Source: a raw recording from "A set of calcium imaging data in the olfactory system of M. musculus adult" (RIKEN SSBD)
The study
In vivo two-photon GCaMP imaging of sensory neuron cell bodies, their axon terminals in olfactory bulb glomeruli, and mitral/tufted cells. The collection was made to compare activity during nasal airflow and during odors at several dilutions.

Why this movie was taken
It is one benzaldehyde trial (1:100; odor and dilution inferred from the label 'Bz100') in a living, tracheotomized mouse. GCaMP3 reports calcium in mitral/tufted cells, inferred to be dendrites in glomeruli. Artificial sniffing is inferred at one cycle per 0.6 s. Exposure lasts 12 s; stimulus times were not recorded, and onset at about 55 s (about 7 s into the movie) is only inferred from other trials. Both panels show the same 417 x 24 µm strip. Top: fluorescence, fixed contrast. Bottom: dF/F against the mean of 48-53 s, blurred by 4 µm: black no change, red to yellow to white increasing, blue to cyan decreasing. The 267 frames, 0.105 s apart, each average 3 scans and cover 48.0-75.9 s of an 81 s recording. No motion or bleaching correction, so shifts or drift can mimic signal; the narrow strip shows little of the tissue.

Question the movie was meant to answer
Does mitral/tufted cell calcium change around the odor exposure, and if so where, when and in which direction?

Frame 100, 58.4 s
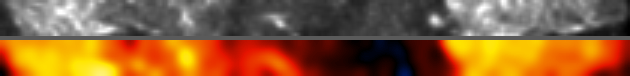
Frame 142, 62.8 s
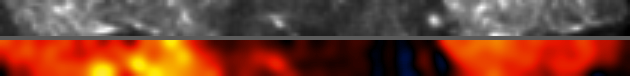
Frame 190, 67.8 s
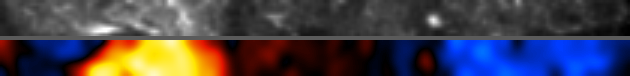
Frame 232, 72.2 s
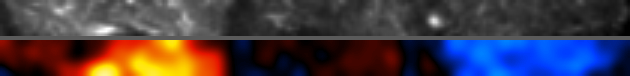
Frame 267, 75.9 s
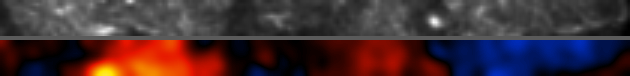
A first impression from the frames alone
Undershoot removes far more signal than the airflow rhythm contains, so a tonic calcium component is switched off. Seen: the region falls to about half its pre-odor brightness by 69-70 s and recovers over several seconds, with the undershoot filling about the same territory that had been excited. Before odor the sniff-locked swing there was only about 7% either side of the mean. Inference: losing the phasic airflow response alone cannot produce a drop of about 50%. The dendrites must have carried a large steady calcium load before odor, from tonic firing or tonic sensory release, that is then suppressed. The size also implies that the pre-odor mean is not a silent baseline, so dF/F understates the absolute excited range elsewhere. An intrinsic hyperpolarization, suppression of external tufted pacemaking, or silencing of tonic receptor-neuron firing are candidates.

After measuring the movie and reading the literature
After odor, one glomerulus drops below resting brightness
In four of four trials, one olfactory bulb glomerulus dims below its pre-odor level when a 12-second odor ends and briefly stops following the sniff rhythm; the size of the drop alone does not prove a separate steady calcium load, although its slow recovery hints at one.

During benzaldehyde the right-hand glomerulus brightens with every sniff. When the odor response ends at about 67 s, it falls within two seconds to below its pre-odor level and recovers only slowly. This is seen in four of four trials of the same field. The left glomerulus, also excited, does not undershoot. Image shift is at most 0.6 pixel, and other tissue does not dim below baseline, so bleaching or motion is an unlikely cause, although there is no calcium-insensitive channel.

The size needs correction. The raw measure gives -30% here and -19 to -22% in the other trials. The gray panel gives -48% here because its black level is raised. The true drop probably lies between.

The sniff rhythm almost vanishes with the brightness, from 3.2-4.2% to 0.4-0.7%, in four of four trials. A 4% rhythm planted in those same frames would have been found. The left glomerulus kept most or all of its rhythm, so air was still flowing. Ongoing activity in this one glomerulus was silenced; the cause and site are untested.

The reader argued that so large a drop must reveal a steady calcium load, because the rhythm is small. That step does not hold. A slow indicator adds successive sniffs into a pedestal with a small ripple. Sniff troughs during odor limit its decay time to 0.39-0.42 s, and at that limit only 1-30% of the pre-odor drive is unmodulated. With a faster decay, 0.2 s, about half would be. Size alone therefore cannot decide.

The recovery gives better evidence, and it goes partly against a purely rhythmic account. In four of four trials the rhythm is back to 45-68% of its pre-odor size when the mean has regained only 7-17%; later the lead is clear in three of four. One phasic drive above a fixed floor cannot do this with the measured decay. A slower steady component, as the reader proposed, would; so might a sharper sniff response or slow drift. I give a real steady component about 35%.

Reduced receptor-neuron drive is my preferred cause, by inference. Undershoot depth halves over trials while absolute excitation barely changes, which fits poorly with an afterhyperpolarization set by excitation. The spared left glomerulus argues against broad lateral inhibition.

The nearest paper opened is PMC8059884, which ties below-baseline mitral/tufted calcium to reduced glutamate. What remains new is the post-excitation undershoot with loss and early return of the rhythm. The likely source paper could not be read. Airflow-off in the same field would settle the question.

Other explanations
1. A separate steady component also switched off (the reader's claim): about 35% likely as a real neural component; it can coexist with the main explanation. For: rhythm leads the mean in 4/4; swing/mean is smaller before odor (0.14-0.18) than during odor (0.22-0.23). Against: size alone does not need it; trial 4 leaves only 0.01-0.06 unmodulated; drift, a changed waveform or slow calcium clearance could imitate it.

2. Lateral inhibition from the neighboring zone (columns 45-70, +77 to +89% on the floor): about 15% as main cause. Against: the left glomerulus, nearer to it, stays +4 to +18% in 4/4, and depth shrinks over trials while the neighbor does not. Glomerulus-specific inhibition is not excluded.

3. Intrinsic afterhyperpolarization: untested, about 20% as main cause. Absolute excitation is 0.245, 0.242, 0.233, 0.231 while depth is 0.115, 0.069, 0.065, 0.055, which fits poorly with an AHP set only by excitation. Silencing down to a fixed floor still fits.

4. Receptor-neuron adaptation or post-odor suppression: about 40% as main cause; inferred, not tested.

5. Airflow stopped: rejected, left region rhythmic in 4/4.

6. Bleaching, motion, focus: a global change is rejected; a local focus change is very unlikely given reversibility, 4/4 repeats and shifts of 0.6 px or less, but there is no reference channel.

7. Display: explains the exaggerated 'half', not the undershoot.

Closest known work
NEAREST: PMC8059884 (opened as passages): dual glutamate and calcium imaging in mouse mitral/tufted dendrites. Suppressive calcium responses are nearly always accompanied by glutamate suppression, related by the authors to OSN adaptation, receptor-level inhibition or reduced external tufted drive. Same: below-baseline glomerular calcium from loss of ongoing drive. Differs, and left as new: undershoot after strong excitation, near-loss of sniff rhythm, and rhythm recovering before the mean.

PMC7378796 (opened as passages): sniff-locked baseline of OSN terminals, mitral and tufted cells, with indicator kinetics. Differs: no post-odor drop in the passages read.

PMC6597857 (opened as passages): detecting suppression with GCaMP depends on ongoing baseline; clean-air inhalation can evoke suppression. Differs: inhalation-triggered, not post-odor.

PMC4585128 (opened as passages): after 30 s odor, later responses fall to ~70% for minutes, attributed to the periphery; no undershoot found by keyword.

PMC3578271 (opened as passages): OFF and INHIBITED juxtaglomerular cells. Differs: single cells, reduction at odor onset.

PMC3610170 (opened as passages): GCaMP2 glomerular signal predicted by summing sniff transients, the logic used here.

PMC6397952 (opened as passages): mitral/tufted responses to concentration steps; adaptation proposed.

PMC4463813 (abstract only): mitral-cell afterhyperpolarization.

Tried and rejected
Global bleaching or gain: other regions do not dim below baseline, though the spot in _4 falls ~6-9%. Airflow stopped: left region rhythmic. 'Half' as a true size. Averaging: 3-scan averaging passes ~95% of a 1.66 Hz swing, and a planted 4% rhythm survives. Excitation-scaled afterhyperpolarization and simple lateral inhibition: poor fit, not excluded. A purely phasic account with a fixed floor, my first reading: fails in early recovery 4/4. The tau 0.44 s used first is slightly too long, since it gives negative drive in the odor period in 4/4 (-0.07 to -0.10); re-run at the cap. Recovery deconvolution goes as low as -1.14, showing floor sensitivity. Depth against sniff amplitude (r 0.93, n=4) and spatial correlations were not counted, as both follow baseline brightness. One script failed on a reshape and was redone.

